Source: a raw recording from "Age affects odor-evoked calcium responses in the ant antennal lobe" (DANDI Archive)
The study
The authors image calcium in the antennal lobe of living clonal raider ants (Ooceraea biroi), either about two weeks old (nurse-like) or about two months old (forager-like), and ask whether odour coding differs with age. Ants received five general odorants and two alarm pheromones, at 3% or 48% in paraffin oil.

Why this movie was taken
It is one of many recordings across odours, doses and ages, not chosen for what it shows. This 61-day-old worker (line B) was given 3% 4-methyl-3-heptanone, an alarm pheromone, triggered from 2.4 to 7.4 s. GCaMP6s reports calcium in Orco-positive olfactory sensory axons in the glomeruli of the right antennal lobe. Two-photon; up is lateral, right is anterior. Top row: mean of 4 planes 25-70 µm deep; bottom row: mean of 4 planes 85-130 µm deep. Left: fluorescence; right: change from the mean of the first 3 volumes (dark grey none, brighter a rise, black a fall). 40 volumes, 1.21 s apart, 0-47.18 s; 0.385 µm per pixel. Only 8 of 33 planes are used, so some glomeruli are missed. Planes were aligned in x and y only; depth shifts can cause flicker or mottling, and bleaching slow dimming.

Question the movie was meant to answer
Does calcium in the glomeruli change around the odour, and if so where, when and for how long?

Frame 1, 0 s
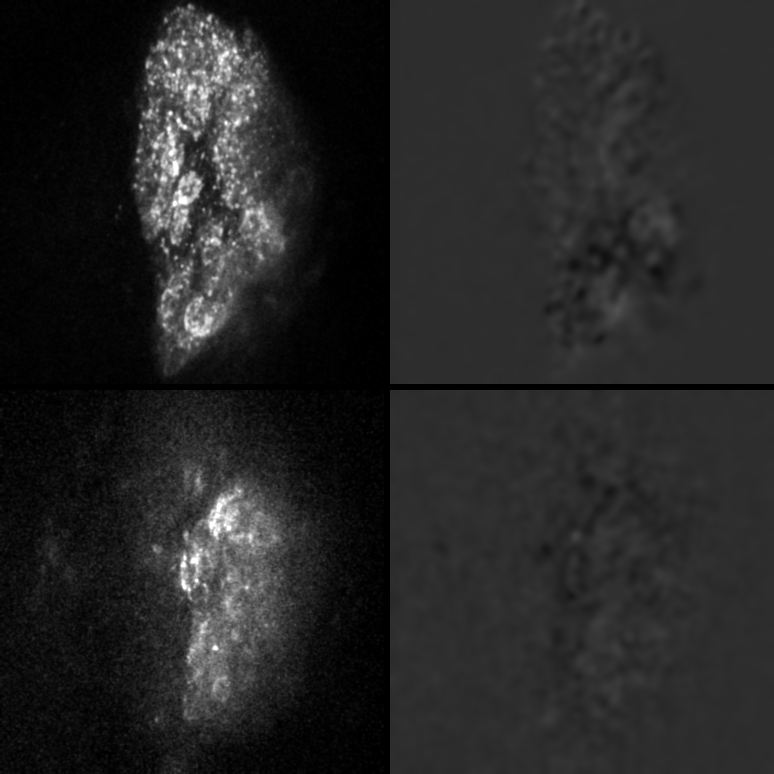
The olfactory sensory axons of this ant's right antennal lobe are at rest before the odour arrives, holding enough GCaMP6s signal to outline the glomeruli they form. Each axon comes from a neuron in the antenna that uses Orco with an odorant receptor; in insects, axons sharing a receptor generally converge on one glomerulus, where they drive projection neurons and are shaped by local interneurons. When receptors bind odour, spikes open calcium channels in the axon terminals, so a GCaMP rise reports sensory input rather than the lobe's output.

In the shallow planes the axons fill a dense, speckled neuropil, with several glomeruli standing out as rings or ovals near the central gap and at the medial end; the gap probably holds processes that lack the sensor. The deeper planes show fewer distinct glomeruli, partly because scattering dims them. Resting brightness reflects sensor amount and axon density as well as calcium, so bright glomeruli need not be active.

No glomerulus stands out with a clear rise. The faint mixed light and dark patches in the medial shallow lobe suggest slight tissue movement, though weak spontaneous activity is possible. The test is whether 4-methyl-3-heptanone will recruit few or many glomeruli, and for how long.

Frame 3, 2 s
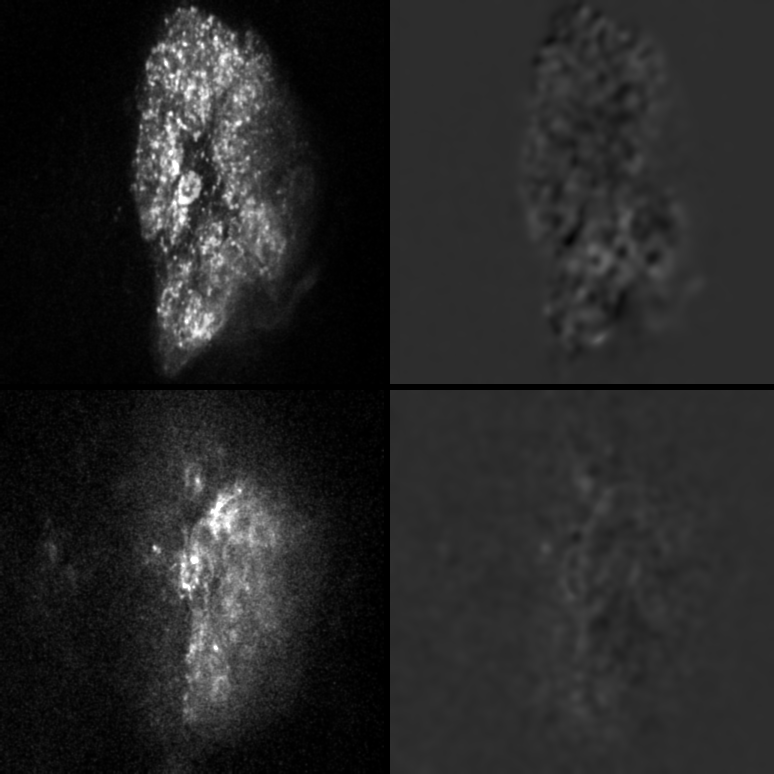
The sensory axons still show no odour response. What changes is the position of the tissue, as the lobe has probably moved slightly in depth. In the medial shallow lobe, the large ring-shaped glomerulus loses its clean outline and turns patchy, while small rings nearer the central gap come into view and a faint strand appears beyond the anteromedial edge, perhaps axons or sheath just outside the lobe. Rises and falls sit side by side, even within single glomeruli. Calcium entry into axons sharing a receptor should instead brighten a whole glomerulus, so movement explains this better, perhaps from muscle contraction or haemolymph pumping in the living ant. The deeper lobe shifts too: the posterior margin of a small ring-shaped glomerulus and a separate cluster posterolateral to the lobe brighten by about a tenth, the margin as a thin line.

The odour valve is only now being triggered, and the pheromone must still reach the antenna, bind receptors and drive spikes into the terminals, so silence here says nothing about sensitivity. This volume also belongs to the baseline, so that baseline mixes slightly different depths, and small, mottled changes later will need caution.

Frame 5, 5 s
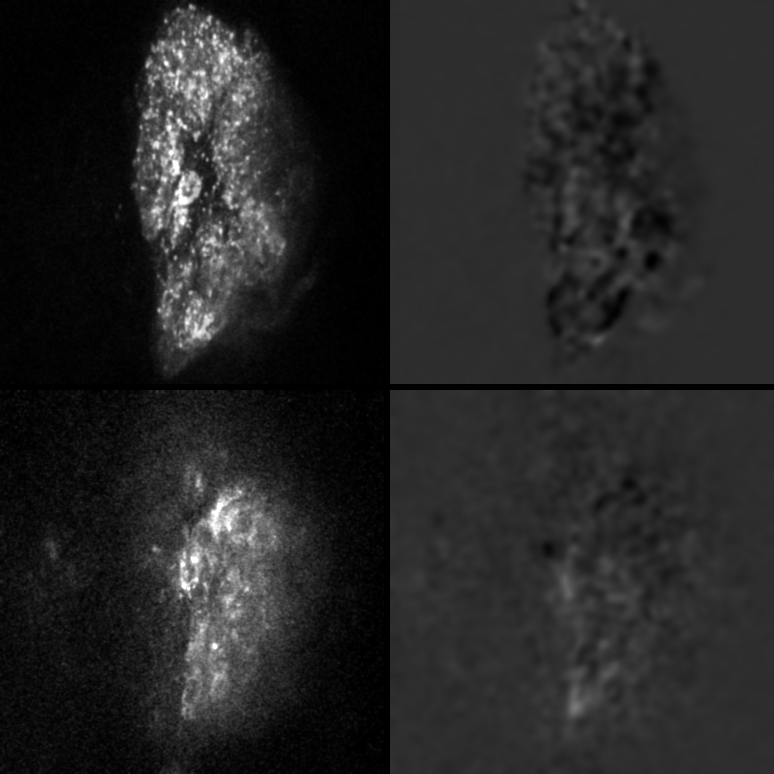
The sensory axons show no convincing odour response yet, although the valve has now been open for over two seconds. Two deep candidates deserve following. One lies at the medial, posterior end, where a small ring-shaped glomerulus sharpens and its outline brightens; that region dimmed about a second earlier, and a bright spot just posterior to the lobe fades at the same time. The other runs along the posterior margin of the deeper ring-shaped glomerulus, which was already about 20% above baseline at 4 s and stays there. Its timing fits odour, but it began to brighten before odour could act and it follows an edge. Input should more likely fill a whole glomerulus, so the lobe is probably still shifting in depth.

The shallow glomeruli fit this reading: dark patches spread through the lateral and medial neuropil and the anterior edge, with thin light edges beside them. Inhibition of tonic firing by the odour could lower calcium, but it would not readily explain falls in such scattered fragments. Glomeruli tuned to 4-methyl-3-heptanone may lie outside the sampled planes, or odour delivery may lag the trigger. Persistence in either place would favour a real response.

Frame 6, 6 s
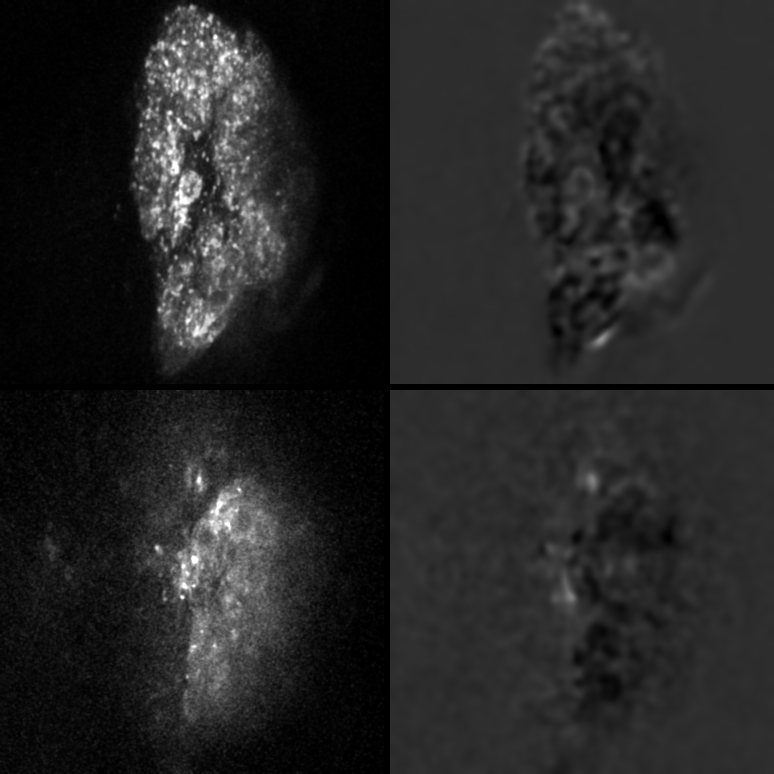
The sensory axons still give no clear odour response, and the deep medial candidate has failed its test: the small ring-shaped glomerulus there loses its sharp outline, and its rise turns into a fall within one volume. The deeper neuropil becomes hazier and dims broadly, while the posterior margin of the deep ring-shaped glomerulus brightens further, to about a third above baseline, with new beads just outside it, and a small separate cluster posterolateral to the lobe sharpens. Loss of detail in one place and gain in another suggests that the lobe has shifted further in depth, bringing different axon terminals into the sampled planes.

In the shallow lobe, the thin bright sliver at the anteromedial edge looks like a displaced boundary. A rounded anteromedial patch also rises, roughly the size of a glomerulus, but the tissue just lateral to it falls, so movement could explain both. The posterior margin, the posterolateral cluster and this patch are the rises to follow. The valve is still open, and a weak pheromone response could be hidden by the movement.

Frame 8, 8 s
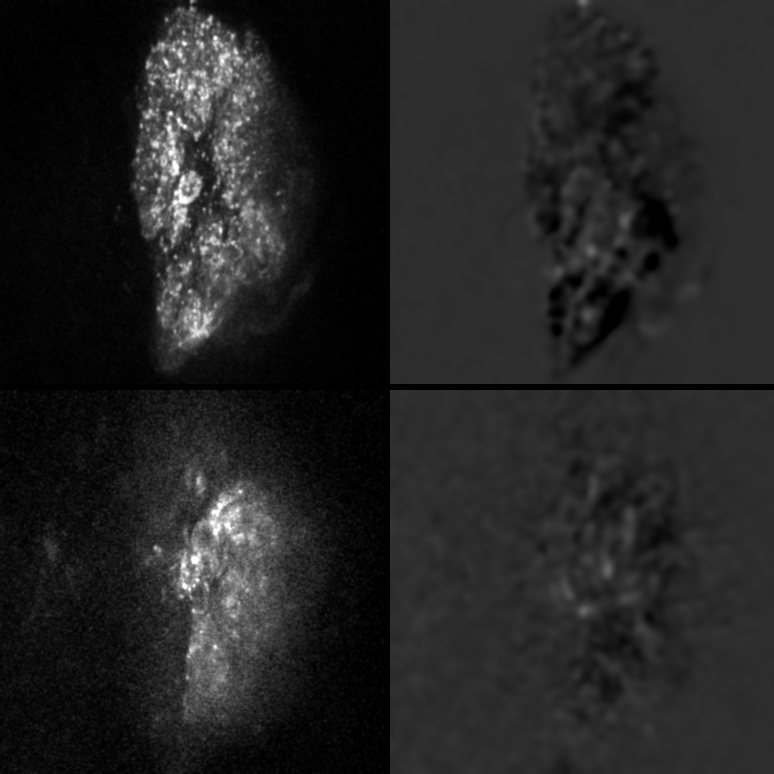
The sensory axons have passed through the whole odour pulse without a convincing calcium rise filling a sampled glomerulus; the valve has just closed. Two of the three rises being followed have failed: the deep posterolateral cluster and the shallow anteromedial patch lose theirs within about a second, while the odour was still on. The third has not. The posterior margin of the deep ring-shaped glomerulus drops from about a third above baseline to about a tenth, but has stayed raised in every volume since 4 s. GCaMP6s decays slowly, so weak sustained input is possible there. However, the rise is a streak about 8 µm long beside beads that come and go, more like a glomerular edge changing depth.

The strongest changes are falls. The anterior shallow edge deepens to about a quarter below baseline, and the medial end develops a dark rim around a small brighter core, while a curved strand just outside the lobe remains visible. Since the falls follow the lobe's edges, the tissue has probably shifted or tilted further. Suppressed tonic firing could contribute anteriorly, but would not explain the strand. The deep medial fall weakens over the same volume, so bleaching is not its main cause. A delayed response remains possible, because odour may linger at the antenna.

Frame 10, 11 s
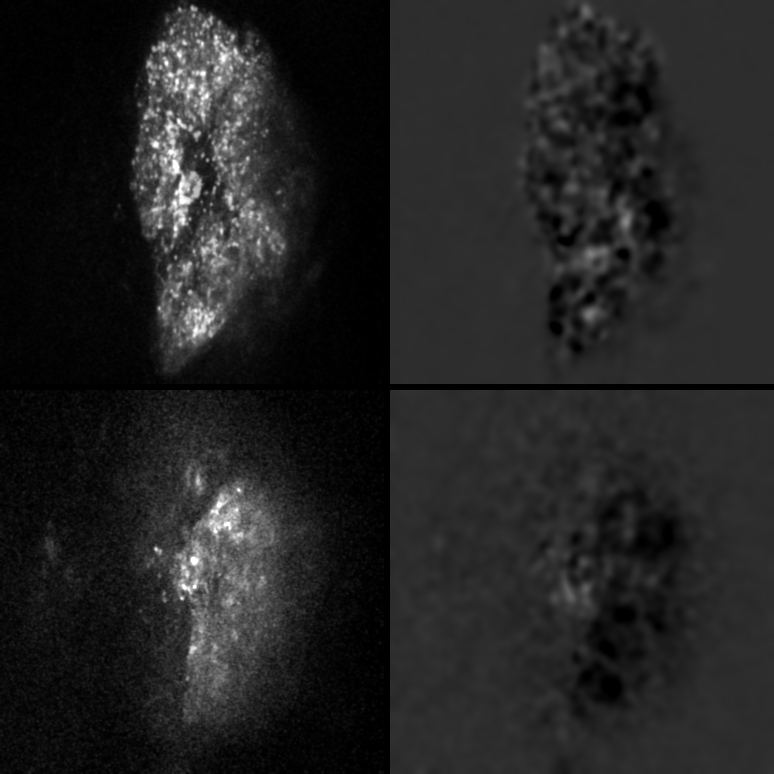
The sensory axons still show no clear odour response, now more than three seconds after the valve closed, and the lobe keeps shifting. In the shallow planes, the dark medial rim breaks up, the thin light edge that replaces part of it lasts only one volume, and the curved strand outside the lobe fades. The ring-shaped glomerulus beside the central gap also loses definition, so the sampled depth has probably changed again.

Two small shallow rises strengthen to about 30% above baseline: the medial core, and a patch between it and the central gap that has been slightly raised since 2 s, before odour could act. Lingering pheromone could add such late input, but dark fragments surround both, and they peak just as the fine structure of the shallow lobe departs furthest from its first appearance.

In the deeper lobe, rounded falls deepen anteriorly and medially, while the posterior margin of the ring-shaped glomerulus remains about a fifth above baseline, as it has through most of the odour pulse. Presynaptic inhibition, or reduced firing after the odour, could lower calcium in whole glomeruli. However, the medial fall had nearly halved at 8 s and fine detail now blurs with it, which favours movement.

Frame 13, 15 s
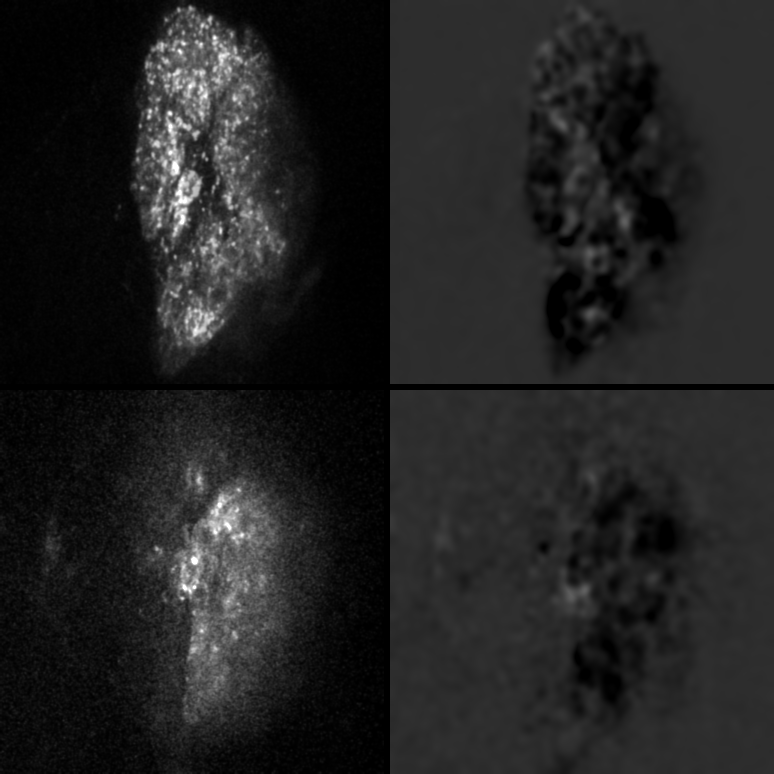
The sensory axons still show no convincing response tied to the odour, about 7 s after the valve closed; the lobe seems to be settling into a displaced position. In the shallow planes, the broken medial falls rejoin within about a second into a dark crescent along the posterior edge, and the anterior fall enlarges. The outside strand reappears with the crescent, as at 8 s, but then fades while the crescent stays dark, so one simple back-and-forth movement cannot explain both. Tilt, slow bleaching or a lasting drop in axonal calcium could contribute.

Both shallow rises being followed shrink. The medial core weakens and stays small, and the patch nearer the gap falls to less than half its 11 s rise, leaving a little ring around a darker centre, more like a displaced glomerular outline than input filling a glomerulus. The deep medial fall eases, then returns within a volume, again favouring movement. The posterior margin of the deep ring-shaped glomerulus outlasts them, varying between about 10% and 30% above baseline. Its persistence leaves weak, prolonged input possible there, but jumps of that size within a second or two suit an edge moving through the sampled planes better than slowly decaying GCaMP6s.

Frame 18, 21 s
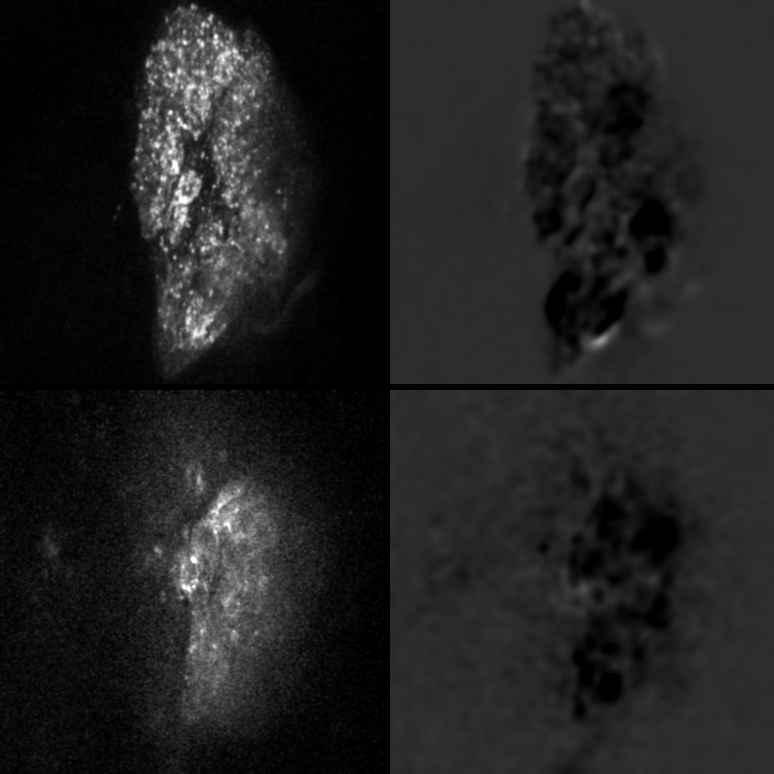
The sensory axons still show no rise convincingly linked to the pheromone, about 13 s after the valve closed, and the last small candidates are fading. The ring-like patch near the central gap is back at baseline from 16 s. The posterior margin of the deep ring-shaped glomerulus, still nearly a fifth above baseline at 17-19 s, has almost gone by 21 s.

The anterior falls continue. The larger rounded patch at the anterior shallow edge is about a third below baseline in every volume, the smaller one varies more, and the deep anterior fall is still deepening, to about 30% by 21 s. A drop in axonal calcium, such as reduced tonic firing, is therefore hard to dismiss. The shallow lobe as a whole has dimmed by 10-15%, probably in part by bleaching, so some of each fall is shared; the bright ring-shaped glomerulus beside the gap loses only about a tenth, so even bleaching cannot explain the rest. A lasting depth shift remains possible. The larger shallow fall became clear during the pulse at about 5 s but had begun to drift down before it.

The lobe has not settled: the deep medial fall eases, then returns, and the outside strand reappears with a bright sliver at the anteromedial edge.

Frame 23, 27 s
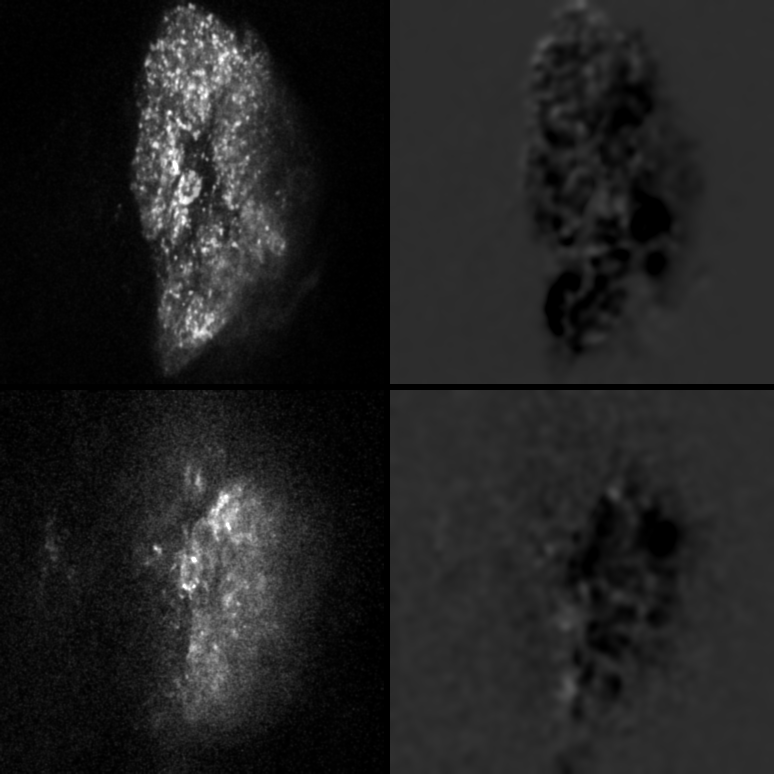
The sensory axons still show no rise tied to the pheromone, about 19 s after the valve closed, but the lasting falls now separate better from the movement. In the deep lobe, the medial fall nearly clears at 22 s, returns, spreads through much of the neuropil at 25 s and eases again within one volume. Calcium leaving many glomeruli and returning together that fast is less likely than another depth shift.

The shallow patch near the central gap, lost since 16 s, also returns at 22-23 s to about 20% above baseline, then goes within a volume. The shallow lobe's fine structure briefly resembles its state at 11 s, when the patch was brightest, so this rise probably follows tissue position, which weakens its case as late odour input.

The rounded deep anterior fall stays dark even as its surroundings recover, as does the larger of the two anterior shallow patches; the smaller keeps varying. Calcium in these axons may therefore have dropped, perhaps because they fired tonically during the baseline and then quietened. Their position near the lobe's edge still leaves a lasting tilt possible, and nothing ties the drop to odour. Near the deep posterior margin only changing fragments remain, slightly above baseline, more like a moving boundary than sustained input to one glomerulus.

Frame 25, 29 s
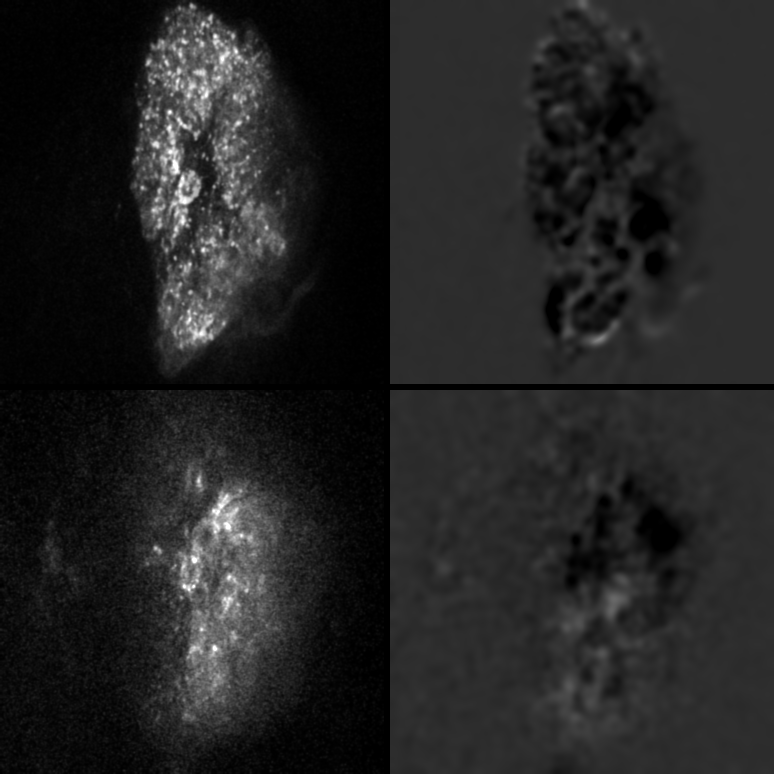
The sensory axons still show no rise linked to the pheromone, about 22 s after the valve closed, though the deep lobe gains a new bright patch. At 28 s a rise about the size of a small glomerulus appears in its middle and holds into the next volume, while the surrounding medial falls ease. Spontaneous firing in one set of axons could do this, but sharper spots and short streaks appear there as the ring-shaped glomerulus at the posterior edge loses its clean outline. In the shallow lobe, a thin light rim forms along the medial end beside dark tissue, and the outside strand returns. Changes at both depths together suggest another shift of the tissue.

The deep anterior fall and both anterior shallow falls survive this shift too, so a lasting drop in axonal calcium remains possible there, though unproven. The new patch would gain weight only if it stayed bright when the strand next fades.

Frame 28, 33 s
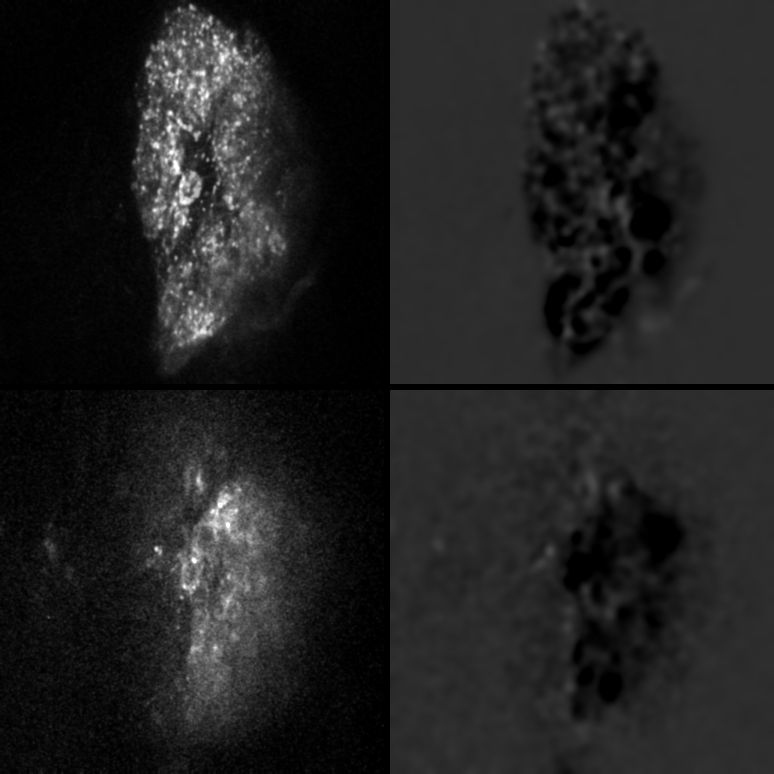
The sensory axons still show no rise linked to the pheromone, about 25 s after the valve closed, and the deep bright patch has not lasted. It narrows at 30 s, breaks up at 31 s and is gone by 33 s. A steady fade over a few seconds could be GCaMP6s decaying after a spontaneous burst, and the patch did briefly outlast the outside strand, which dims at 30 s and then partly returns. However, falls spread through the medial deep lobe over the same volumes, the neuropil there grows hazier, and the light shallow medial rim turns dark. Another depth shift therefore remains the simpler explanation, though the strand is not a reliable guide to movement at both depths.

The deep anterior fall and both anterior shallow falls persist. Two rounded falls also deepen at the deep medial end, but this tissue has darkened and recovered before, so they are weak evidence that axons quietened.

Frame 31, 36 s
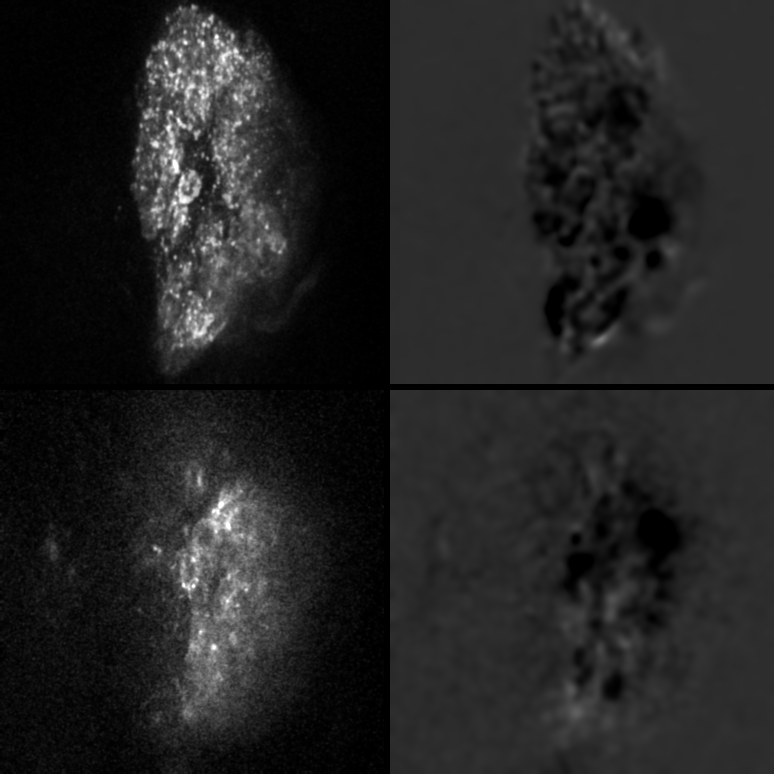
The sensory axons still show no rise linked to the pheromone, about 29 s after the valve closed, and the lobe has probably drifted back toward its position near 28 s. The light patch in the middle of the deep lobe returns gradually from 34 s, now as streaks between dark fragments, while the medial falls ease. By 36 s the thin light shallow medial rim and the outside strand are clear again too. Spontaneous bursts in one set of axons would have little reason to recur with these edge changes, so this weakens the case that the earlier patch was activity. New light streaks along the anterolateral shallow edge and a haze at the deep medial end also follow the lobe's borders.

The deep anterior fall and the larger anterior shallow fall stay dark throughout. A lasting drop in their axons' calcium remains possible, but a slow tilt beneath the faster movement could also explain it.

